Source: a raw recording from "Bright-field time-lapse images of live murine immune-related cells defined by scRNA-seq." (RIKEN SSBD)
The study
The depositors filmed single live mouse cells in bright field (Nikon Ti2-E, 20x objective), then isolated each with an automated cell picker and assigned its type by single-cell RNA sequencing. One set covers three cell lines; the other, which includes this movie, covers CD4+ T, CD8+ T and B cells from peripheral blood.

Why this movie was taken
It is one of many recordings in a collection linking the appearance of live cells to their sequenced type, and was not chosen for any event. It shows one primary CD4+ T cell, unlabelled. Grey level is optical contrast and depends on focus; it is not a reporter. There is one focal plane and one panel: 30 frames, 1 min apart, 0 to 29 min. The field is a 32 x 32 µm crop, enlarged 4x from 100 x 100 pixels (0.08 µm per pixel as shown), so fine detail is limited. Contrast is fixed; no frames were dropped or averaged. The crop appears to be re-centred on the cell, so travel cannot be measured. No treatment or control is recorded; medium, temperature and substrate are unknown.

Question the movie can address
What do the outline, size and internal texture of this cell look like over 29 min, and do they change?

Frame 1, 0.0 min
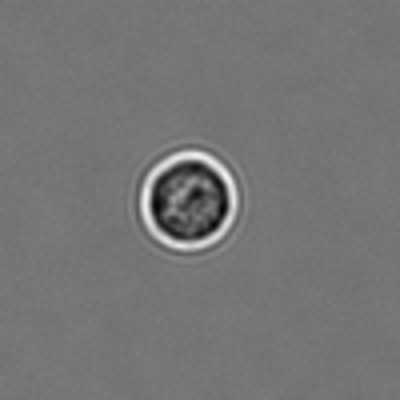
A resting CD4+ T cell is built for waiting and patrol: a large nucleus of mostly condensed chromatin, a thin rim of cytoplasm holding a few mitochondria, and a cortex of actin under a membrane folded into microvilli. In other work, ERM proteins, which tie the membrane to actin, are constitutively active in resting leukocytes and help keep them symmetrical and under tension (PMC7073024). Chemokine or antigen-receptor signals can loosen that cortex, so the cell polarises, with a leading edge and a trailing uropod, or spreads; activation over about a day enlarges it. This recording asks whether one blood-derived cell, later typed by sequencing, holds its outline, size and texture over 29 min with no recorded stimulus.

At the start the cell is alone, rounded and unpolarised. It measures roughly 6.5 to 8 µm across, depending on where in the bright refractive rim its edge is placed, which fits a small, unactivated lymphocyte. The outline is smooth, with slight flattening in places but no lamellipodium, uropod or bleb. Its mottled interior probably reflects chromatin clumps overlaid by organelles, though without a label and in one focal plane I cannot separate them. The sharp, unbroken edge gives no sign of lysis, but a single frame cannot establish viability.

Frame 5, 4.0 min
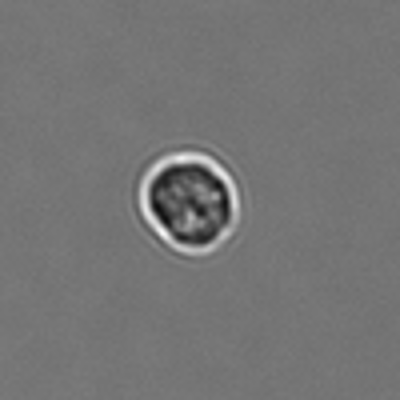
The T cell does not hold a fixed sphere; its outline changes from minute to minute without settling into a polarity. It goes from nearly round to bluntly angular at 1 min, oval at 2 min and round again at 3 min. Now it is an oblique oval, flattened along one flank and slightly indented on the other. Its overall size stays about the same, and no corner persists or grows into a leading edge or uropod, so this is not sustained spreading. The cell is nevertheless travelling: judged against the fixed background texture it has moved about 12 µm in 4 min, about half of that in the last minute, in one general direction. Without a polarised shape, drift or rolling is the likelier cause, though crawling is not excluded.

One plausible source of the shape changes is a live cortex in which local actin assembly and myosin contraction briefly unbalance tension, letting the membrane bulge and then recover. Rolling of a slightly irregular, loosely attached cell could also present different profiles; thermal motion alone could turn a free sphere of this size by roughly 40° in a minute. Such turning would help explain why the internal mottling rearranges each minute, faster than I would expect chromatin alone to reorganise. One-minute sampling in a single plane cannot separate rolling from active deformation, and both may contribute.

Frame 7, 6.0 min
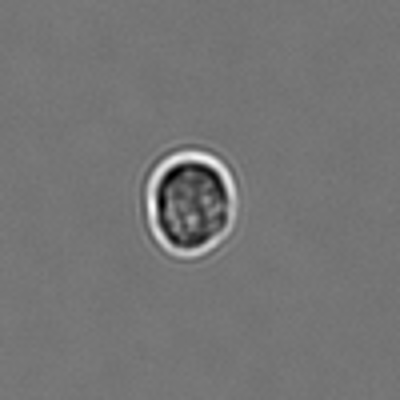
The T cell rounds up and then elongates again within two minutes, so its cortex seems able to recover a smooth shape but not to hold it. At 5 min the oblique oval with its shallow indentation has become nearly circular. By 6 min the cell is about 1.2 times as long as it is wide, along a different axis, with projected area much the same. That fits redistribution of a roughly constant volume better than swelling or spreading.

One flank stays slightly flattened through all three frames, on the side that was indented at 4 min. If this is the same patch of cortex, extensive rolling becomes less likely and local cortical tension or weak contact with the substrate more plausible, but nothing marks the patch and rolling is not excluded. The opposite end remains broad and smooth, with no leading edge or uropod. The internal mottling changes again, but a small focus shift could contribute, so I would not read it as nuclear reorganisation.

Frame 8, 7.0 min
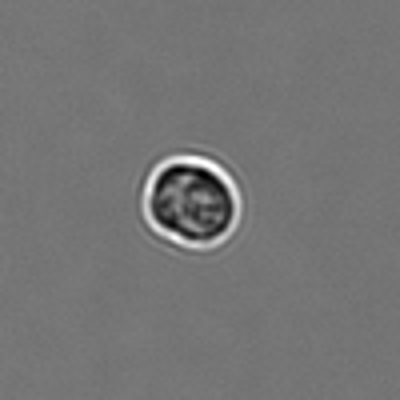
The T cell reshapes again within a minute, and the flattened patch I was following does not stay put. That side is now convexly rounded, while a shallow indentation lies on a neighbouring side of the cell. My tentative 6 min argument for one stable, weakly attached patch is therefore weaker. A simple turn in the plane does not fit well either: the flattening sat near one end of the long axis, whereas the dent now lies midway along a flank. Either the cell tipped out of plane as it rolled, or its cortex relaxed in one place and drew in at another, probably through local changes in actomyosin tension.

Projected area and elongation stay about the same, and neither end spreads or narrows into a tail, so polarisation has not begun. The interior now shows a curved pale band beside a rounder mottled region, perhaps a nuclear contour or fold, but a new viewing angle or focus could produce it.

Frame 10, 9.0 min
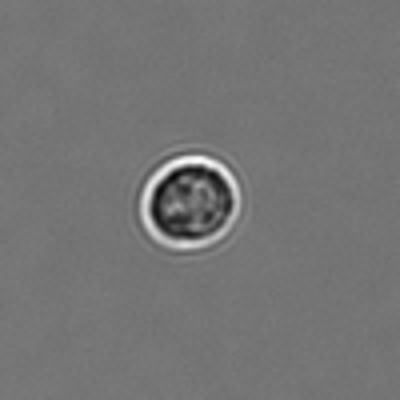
The T cell loses its dent within a minute and returns to a smooth, blunt oval, so the indentation was transient and not the start of a waist or uropod. At 8 min the cell is mildly elongated with faint flattening along its flanks. At 9 min it is no rounder, still about 1.1 times as long as wide, but its long axis points another way, with projected area much the same.

The axis could be read as turning in one sense from 7 to 9 min, but simple in-plane rotation of a rigid cell should have carried the dent along, and it did not. The cortex probably relaxed and tension smoothed the surface, or the cell tipped so the dent left the profile.

The curved pale band I suggested might be a nuclear fold is not recognisable in the finer mottling at 9 min, which weakens that reading; view or focus could explain it. At this sampling the cell remains unpolarised, fluctuating around a compact shape.

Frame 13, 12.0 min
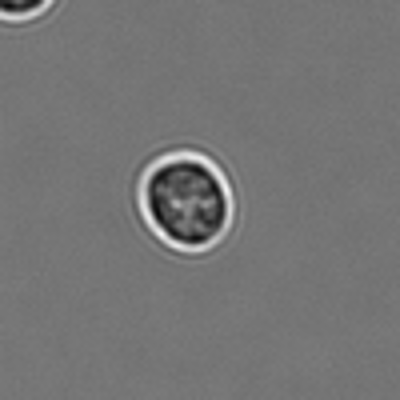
The T cell passes through another round-to-oval cycle without polarising. At 10 min it is nearly circular, and at 11 min one side draws out into a blunt corner. By 12 min that corner is gone and the cell is a smooth oval, roughly 1.2 times as long as wide, with its long axis about perpendicular to that at 9 min. The turn in one sense I suggested from 7 to 9 min therefore need not be a continuing rotation, because the axis is poorly defined when the cell is round. Projected area stays similar, so spreading or swelling remains unlikely.

A second cell enters the edge of the view at 12 min, its rim still roughly 15 µm away and not touching. Neither cell is firmly anchored. Against the background texture the T cell has travelled about 8 µm since 9 min, in steps from under 1 to nearly 5 µm, and in the last minute it moved away from the newcomer, which must therefore have moved farther to come into view. Such intermittent travel without a polarised shape makes drift and rolling more plausible for the T cell, alongside cortical fluctuation, and either could accompany the reshuffled interior mottling.

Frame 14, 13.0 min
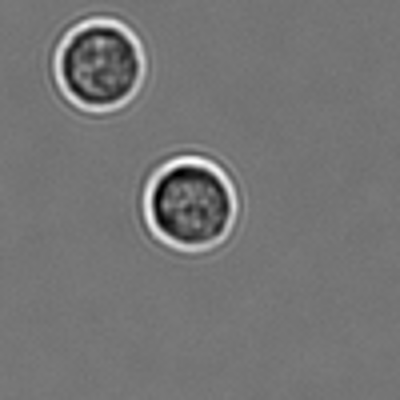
The T cell rounds up again, from the oval at 12 min to a nearly circular profile with a projected area about 6% smaller. This fits cortical tension restoring a compact shape at constant volume, or an ovoid cell tipping so that its long axis lies nearer the optical axis. The internal mottling is finer and rearranged, with a darker crescent along one side; tipping, organelle movement or a focus shift could each produce that.

The neighbour is now wholly in view, similarly sized and nearly round, its type unknown. The centre-to-centre distance falls from about 23 to 13 µm, leaving a gap of roughly 6 µm. Nearly all of this is the neighbour's travel: it covers about 9 µm against the background texture while the T cell moves less than 1 µm. In other work, naive CD4+ T cells given chemokine crawl at about 14 µm/min on an adhesive surface, but as polarised, adherent cells (PMC10562802), and neither cell shows a leading edge or uropod here. Drift or rolling of the neighbour therefore seems more likely than directed approach, although one-minute sampling could miss brief polarisation. The cells do not touch, so the rounding is not a contact response.

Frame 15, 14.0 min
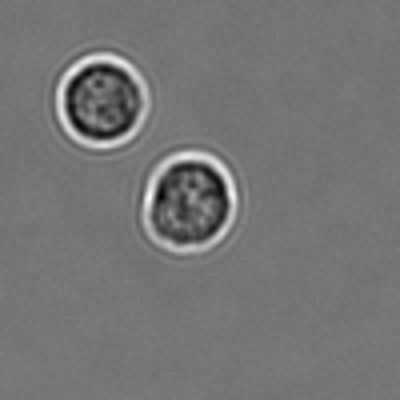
The T cell leaves its round phase for a blunt, lopsided oval, broader at the end away from the neighbour, with one straightened flank and a very shallow dent at the broad end. Its projected area rises about 10% as it lengthens, reversing the drop of the minute before. An ovoid cell tipping its long axis back into view, or a rounded cell drawing out at constant volume, would both enlarge the profile in this way, so swelling is not needed. The straightened flank only partly faces the neighbour, and similar flats appeared while the cell was alone, so I would not call this a response to it.

The neighbour stays nearly round with a faint blunt corner, and its mottling also rearranges within the minute. Rolling of both cells would explain that, though a shared focus change could contribute.

Their centres close from about 13 to 11 µm, leaving a gap of roughly 3 µm, compared with about 10 µm closed the minute before. The neighbour has slowed to about 4 µm in the minute while the T cell moves about 2.5 µm. Such uneven approach without a leading edge or uropod still favours drift or rolling over steady crawling, but does not exclude brief active movement. They remain apart.

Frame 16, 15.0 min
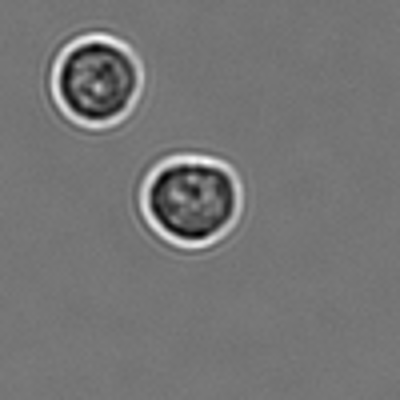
The T cell reshapes again without polarising. Its lopsided oval becomes a shorter, broader one of similar projected area, with the long axis turned by about 70° from that at 14 min. The broad end away from the neighbour now tapers bluntly, while the opposite side is flattened and faintly indented. Turning in the plane alone does not explain this: the earlier dent lay at an end of the long axis, whereas this one lies along a flank. The cell has probably tipped as it rolled, its cortex has shifted tension locally, or both. The internal mottling also rearranges, as tipping would predict, though focus could contribute.

The neighbour stays nearly round, and the approach reverses: the centres move apart from about 11 to 12 µm, without having visibly touched. Neither cell turns back. Both travel in much the same direction, and the T cell, at nearly 5 µm in this minute, outpaces the neighbour at about 3 µm. Shared direction with unequal, fluctuating speed fits loosely held cells carried by a common drift, and weakens any reading of directed approach, although brief crawling between samples remains possible. Neither cell shows a leading edge or uropod.

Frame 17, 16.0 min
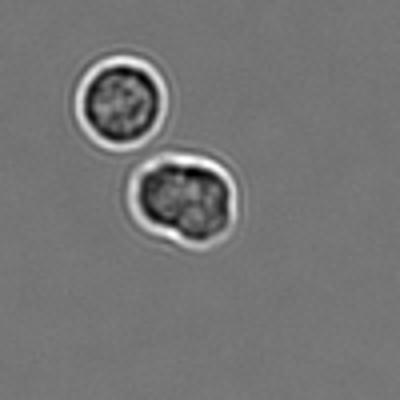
The T cell now deforms more strongly than at any earlier sampled time, pushing out or pinching off in outline a blunt lobe on the side away from the neighbour. The smooth oval of 15 min becomes lobed and longer, about 1.3 times as long as wide, set off by a clear notch on one flank and a shallower dent on another, with projected area about 9% larger. Rolling of a smooth ovoid cannot make such notches, and the neighbour stays sharply round, so focus is an unlikely cause. Active cortical change is therefore more likely here than my recent emphasis on rolling allowed: probably actomyosin contraction at the notches, with actin-driven or pressure-driven bulging between them. The lobe contains mottled material, so it is not an obviously clear bleb. It lies roughly ahead along the cell's last displacement of about 3 µm, as a brief protruding front would, but one frame cannot show that it drove the movement.

The centres close from about 12 to 9 µm as the neighbour, moving the same way at about twice the speed, catches up, leaving a narrow gap of about 1 µm between the outer rims. Contact through fine microvilli would be unresolved, so I cannot tell whether proximity triggered the deformation.

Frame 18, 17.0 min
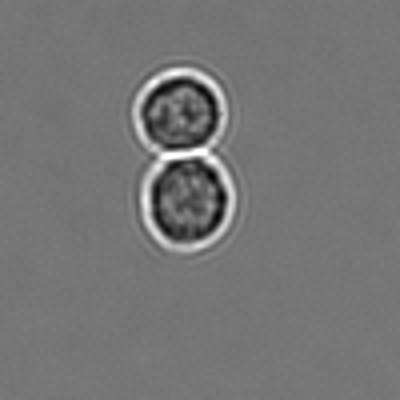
The T cell and its neighbour now come as close as they can be resolved and may be touching. The neighbour catches up, moving about 6 µm while the T cell moves under 2, so their centres close from about 9 to 7 µm and their refractive rims merge into one straight boundary, roughly 4 µm long. That boundary is not by itself evidence of a flat junction: two separate cells with halos overlapping at this spacing would show a similar straight line and a similarly flattened-looking edge, and the neighbour keeps its size and near-round shape. The pair resembles a dividing cell, but the two cells arrived separately.

In other work, LFA-1 binding ICAM-1 holds lymphocytes together, but passive collision or near contact would look similar in one frame, and a straight boundary alone does not indicate an immune synapse.

The T cell has meanwhile withdrawn its lobe and smoothed out its notches, leaving a compact oval about 1.1 times as long as wide with its long axis toward the neighbour, so the possible front at 16 min did not persist. Its cortex probably regained even tension, though whether this preceded the encounter or followed it is unresolved.

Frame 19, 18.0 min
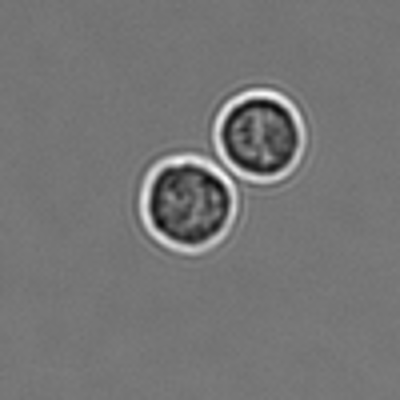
The T cell and its neighbour come apart within a minute, so if they touched, adhesion was probably weak. Their centres move from about 7 to 8 µm apart and two separate rims replace the shared straight boundary. The neighbour is as round and as large as before the encounter, which gives no sign that contact had deformed it. The outer rims still nearly meet, so microvillar tethers could persist unresolved.

The neighbour now lies about 50° farther round the T cell. It got there by keeping much the same course, covering about 9 µm against the background texture while the T cell moved about 2 µm the same way. That is simply passing by, although sliding or rolling along the T cell's surface on the way is not excluded. The T cell keeps a straightened flank toward the neighbour's new position, and a tiny dent lies near the former boundary. These could be local cortical unevenness, or overlap of the two halos in the case of the flank, and similar flats and dents appeared before the encounter. In other work, a T cell's encounter with an antigen-presenting B cell typically lasts more than 20 min (PMC4549951), so this brief meeting gives no support for a stable synapse.

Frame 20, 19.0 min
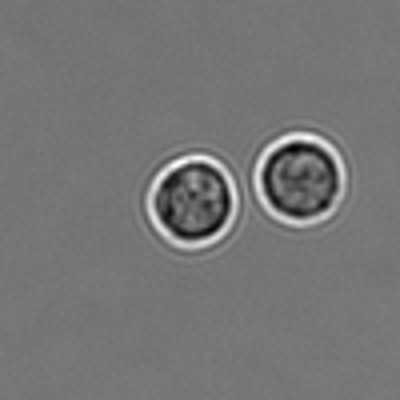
The T cell and its neighbour have now clearly separated, so any contact was brief and at most weakly adhesive. Their centres move from about 8 to 9 µm apart, opening a gap of roughly 1 µm between the outer rims, and the neighbour shifts about 30° around the T cell. Both travel in a similar direction, the T cell by more than 5 µm and the neighbour by about 9 µm, so the faster cell is passing the slower one. This outward motion on a continuing course favours drift over rolling along the T cell's surface. Unresolved membrane tethers remain possible, but none visibly distorts either cell.

The T cell's flattened flank and tiny dent are gone, leaving a smooth, nearly round profile. Its cortex has probably evened out its tension, or the cell has tipped; seeing an ovoid end-on could explain a projected area roughly 10% smaller without volume loss. A dark crescent with a paler pocket now lies on the side away from the neighbour, perhaps an off-centre nucleus beside cytoplasm, though this is a guess. Both interiors rearrange, as rolling would predict. No lasting change in the T cell's outline followed the encounter, which does not exclude signalling.

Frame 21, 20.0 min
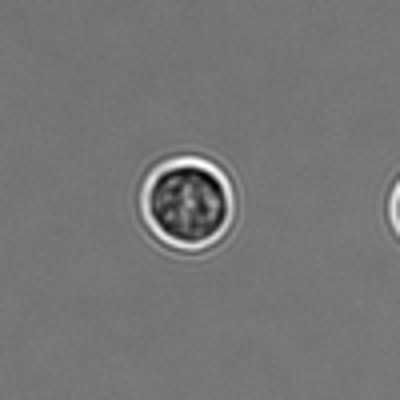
The T cell and its neighbour have parted, making lasting adhesion from the encounter unlikely. Assuming the rim now at the edge of view is the same neighbour, the gap grows from about 1 to 12 µm within a minute. The neighbour did the moving: it travels about 12 µm against the background texture while the T cell moves less than 1 µm. Over the 8 min since the neighbour appeared, the two have gone the same way, the neighbour at about 7 µm/min and the T cell at about 2 µm/min. Two round or near-round cells sharing a direction points to a common drift, with the T cell probably held back at intervals by weak contact with the substrate; brief crawling between frames remains possible. A thin membrane tether could go unresolved, but nothing draws out the T cell's outline.

The T cell's cortex keeps a smooth, nearly circular profile of similar size, with no spreading after the encounter. The dark crescent and pale pocket I guessed might mark an off-centre nucleus are gone from the far side, replaced by a central pale streak and a darker arc partly facing the neighbour. Rolling or a focus shift could do this, so that nuclear reading has no support here.

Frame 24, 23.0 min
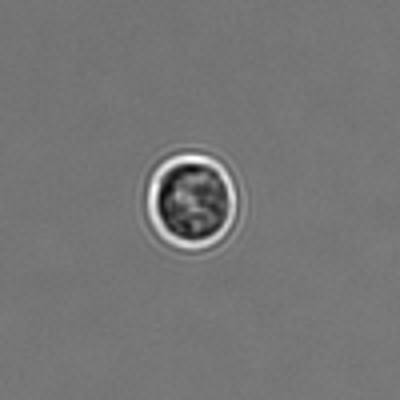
The T cell stays compact and unpolarised after the encounter, but its edge is briefly uneven. At 21 min its refractive rim fades over one flank, with a small dent elsewhere on the outline. That flank is where the rim is usually weakest, in the neighbour as well, which suggests an optical bias; the fading nevertheless exceeds the usual asymmetry and was comparably deep at 1, 4 and 16 min. A locally thinner or sloping edge probably adds to it: a short-lived protrusion, weakened cortical tension, or an irregular cell tipping. Because similar fading came before the neighbour arrived, it is no sign of a response to it.

The rim is complete again by 22 min, so the weak sector gives no evidence of lasting membrane rupture. The cell then looks slightly wider, with a thicker rim and darker border, but is narrower again at 23 min, only about 1.1 times as long as wide. Focus or tipping explains that better than swelling followed by shrinkage. The mottling rearranges each minute, again without a traceable nuclear contour.

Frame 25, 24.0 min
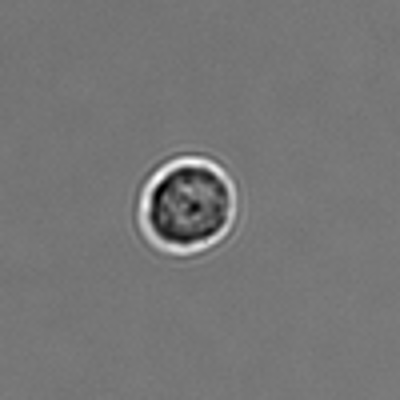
The T cell goes on reshaping around a compact form, its cortex shifting from a smooth, nearly upright oval to a blunter, oblique one with straighter opposing flanks. It stays only about 1.1 times as long as wide, and neither end spreads or narrows, so polarity has still not begun. One straightened flank has a thinner rim with a tiny nick, milder than the faded sector at 21 min. Local actomyosin tension could flatten the cortex there, or a slightly irregular cell may have rolled to show another side.

The projected area is perhaps 10% larger, but it rose and fell similarly from 21 to 23 min, so tipping or focus explains this better than growth or swelling.

Inside, the coarse pale patches give way to finer mottling around one compact dark spot near the centre. This could be a chromatin clump, an organelle or a surface fold seen face-on; unless it persists, it identifies no structure.

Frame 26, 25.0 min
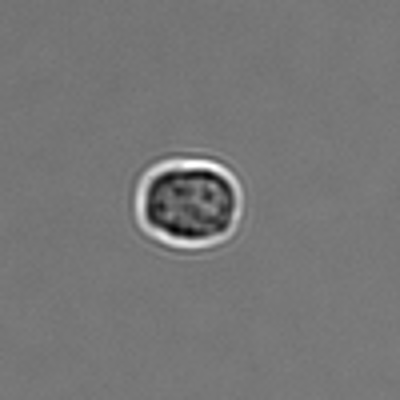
The T cell lengthens within a minute, from about 1.1 to 1.2 times as long as it is wide, while its projected area stays much the same, so it is redistributing its volume or showing another side rather than swelling or spreading. Both ends remain broad and blunt, so this is elongation without polarity: there is still no leading edge or uropod.

One long flank now carries a shallow dent, and the opposite flank is flattened. Actomyosin tension drawing in the cortex along the flanks could produce this shape, and so could an already uneven cell tipping to bring its longer axis into view. The dent is much milder than the notches at 16 min, so it does not by itself demand active contraction.

The compact dark spot near the centre at 24 min is gone, with several weaker spots scattered elsewhere. It did not persist, so it identifies no structure; tipping, organelle movement or a focus shift could each explain its loss.

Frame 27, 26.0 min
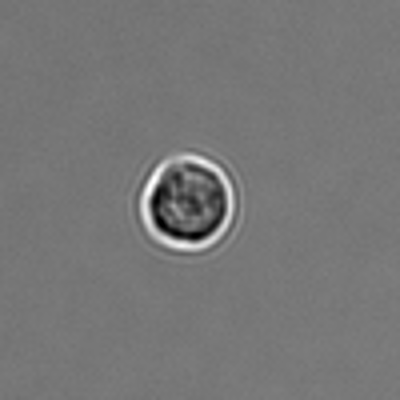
The T cell gives up its elongation within a minute, so the stretch at 25 min was another passing fluctuation and not the start of polarity. Its length-to-width ratio falls from about 1.2 to nearly 1, and the flank dent disappears. The projected area falls by roughly 9%, close to what rounding an oval into a sphere of the same volume would give, so no volume loss is implied. Either cortical tension has pulled the cell back toward a sphere, or an ovoid cell has tipped its long axis toward the viewer; turning in the plane alone would have kept the elongation.

The rounding is not quite even: two straightened stretches of cortex meet at a blunt corner, where the rim thins and the dark border inside it is interrupted. This resembles the faded sector at 21 min but is smaller. Because the rest of the rim stays crisp, a locally sloping edge or a small, low bulge of cortex is more likely than a general focus change. Nothing extends outward as a lamellipodium. The interior mottling has rearranged again, with no spot I can follow from 25 min.

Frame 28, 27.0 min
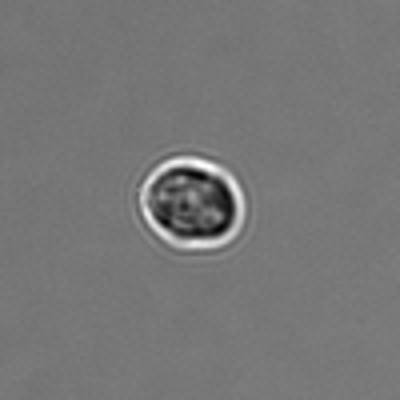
The T cell leaves its nearly round form for a blunt oval within a minute, about 1.2 times as long as wide, so the rounding at 26 min was as brief as the earlier ones. Projected area rises by about 7%, about what lengthening a rounded cell at constant volume, or tipping an ovoid one, would give, so swelling is not needed. Straightened cortex along the lower flanks and a very shallow dent opposite could reflect uneven actomyosin tension; neither end forms a lamellipodium or uropod.

The blunt corner of 26 min has smoothed out. The rim and inner dark border are now weakest at one end of the oval, about 60° around the cell, with the heaviest border still roughly opposite. That arrangement hints that the cell turned, carrying an uneven edge with it, but turning in the plane alone would not lengthen it. Tipping or cortical reshaping must contribute, and the weak edge could instead be a new patch. The interior mottling is again untraceable.

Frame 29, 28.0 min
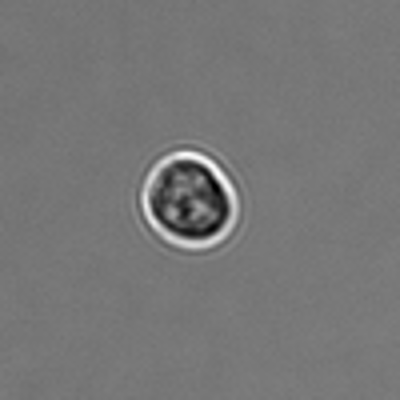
The T cell shortens again, from about 1.15-1.2 to roughly 1.1 times as long as wide, with projected area similar. The straightened lower flanks of 27 min have rounded out, while the cortex near the earlier shallow dent is now a longer straight stretch, giving a blunt, slightly tapered outline. Uneven actomyosin tension that relaxes on one side and persists on the other could do this.

This minute fits local reshaping somewhat better than a large roll. The weakest inner border stays on about the same side and the heaviest remains roughly opposite, so the turn I suggested for 26 to 27 min has not visibly continued. A dark spot near the centre and a pale patch beside it may also persist, an unusual hint of continuity inside the cell, although the surrounding mottling changes and a modest tip could contribute. Their identity is unknown. The cell still forms no leading edge or uropod.

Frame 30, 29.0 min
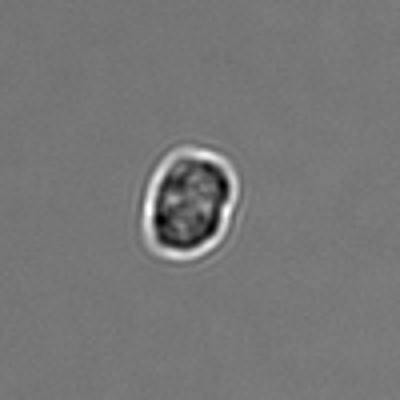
The T cell deforms strongly in the last minute, lengthening from about 1.1 to 1.3 times as long as wide while a sharp notch draws in one flank. The opposite flank straightens and the ends stay broad and bluntly cornered. Projected area rises by about 14%, matching the earlier maximum at 16 min. Part of that is expected when a compact cell lengthens at constant volume, and tipping to bring the long axis into view could supply the rest, so swelling is not required. The inner dark border follows the notch inward, which suggests real cortical indentation, probably by local actomyosin contraction, although rolling could have brought an existing dent into profile. No neighbour is in view, so a notch like those at 16 min need not require a nearby cell.

The dark spot and pale patch I thought might persist at 28 min can no longer be matched, weakening that hint of continuity. Over 29 min, the cell keeps a small, compact body with an intact-looking edge while it travels about 55 µm, and its outline and texture keep changing. No sampled polarity lasts; whether this final elongation would persist is unknown.

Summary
A resting CD4+ T cell stays compact because its actin cortex, under tension and tied to the membrane, resists protrusion; in other work, chemokine or antigen signals loosen it so the cell polarises or spreads. This cell remained small and mostly rounded for 29 min, but its shape fluctuated continually. It alternated between near-round (0, 13, 20, 26 min) and oval (6, 12, 25 min), usually within a minute. Stronger deformations came at 16 min, with a lobe and notches, and at 29 min, with a notch, both about 1.3 times as long as wide; local actomyosin contraction probably contributed to both, while rolling may explain many milder changes. The cell was not stationary: against the fixed background texture it travelled about 55 µm, mostly in one direction and in uneven steps. A second cell entered at 12 min, moving the same way about three times as fast, met the T cell at 17 min, was separating by 18 to 19 min and was far away by 20 min. Contact was not proven and any adhesion was probably weak. Shared drift explains the travel best, with crawling not excluded. No lasting leading edge, uropod or sustained spreading appeared.

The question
The movie answers this partly. Outline clearly changes: the cell is smooth and nearly round at 0 min, oval at 12 min, slightly elongated toward its neighbour at 17 min, bluntly oblique at 24 min and notched at 29 min. Size shows no marked lasting trend; the cell averages about 7 µm across at the crest of its rim. Projected area ranges from about 35 to 44 µm² and tends to rise when the cell lengthens, while the neighbour's stays within about 2%, so these changes exceed edge error. Lengthening at constant volume together with tipping could produce them without swelling. Internal texture is mottled throughout and rearranges nearly every minute, as the dark spot present at 24 min and gone at 25 min shows. What the texture represents, and whether it truly reorganises or only turns, cannot be resolved with one plane and no label. One cell cannot define a CD4+ appearance.

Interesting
1. Notches appeared at 16 min with a neighbour close and at 29 min with none in view. They could mark spontaneous local cortical contraction that need not be triggered by a neighbour. I am moderately confident they are real indentations, less so about cause. Image F-actin and myosin in 3D every few seconds, with and without a myosin inhibitor.

2. The straight boundary at 17 min looks like a flat junction, but overlapping halos of two undeformed cells at that spacing would look much the same. I am fairly sure the cells came within a fraction of a micrometre, unsure that they touched or adhered. Type both cells, label their membranes, block LFA-1, and record calcium to see whether so brief an encounter signals.

3. The mottling reshuffles faster than I would expect of chromatin, so a loosely held cell may be tumbling. Travel is not required, because another CD4+ T cell from the same plate, which stayed put and nearly round, reshuffled its mottling just as completely. Thermal tumbling in place, organelle movement or focus could each do it. Label the nucleus and a few surface points, add tracer beads to measure flow, and compare free cells with gently immobilised ones. If turning dominates, a single snapshot would be an unreliable guide to cell type.

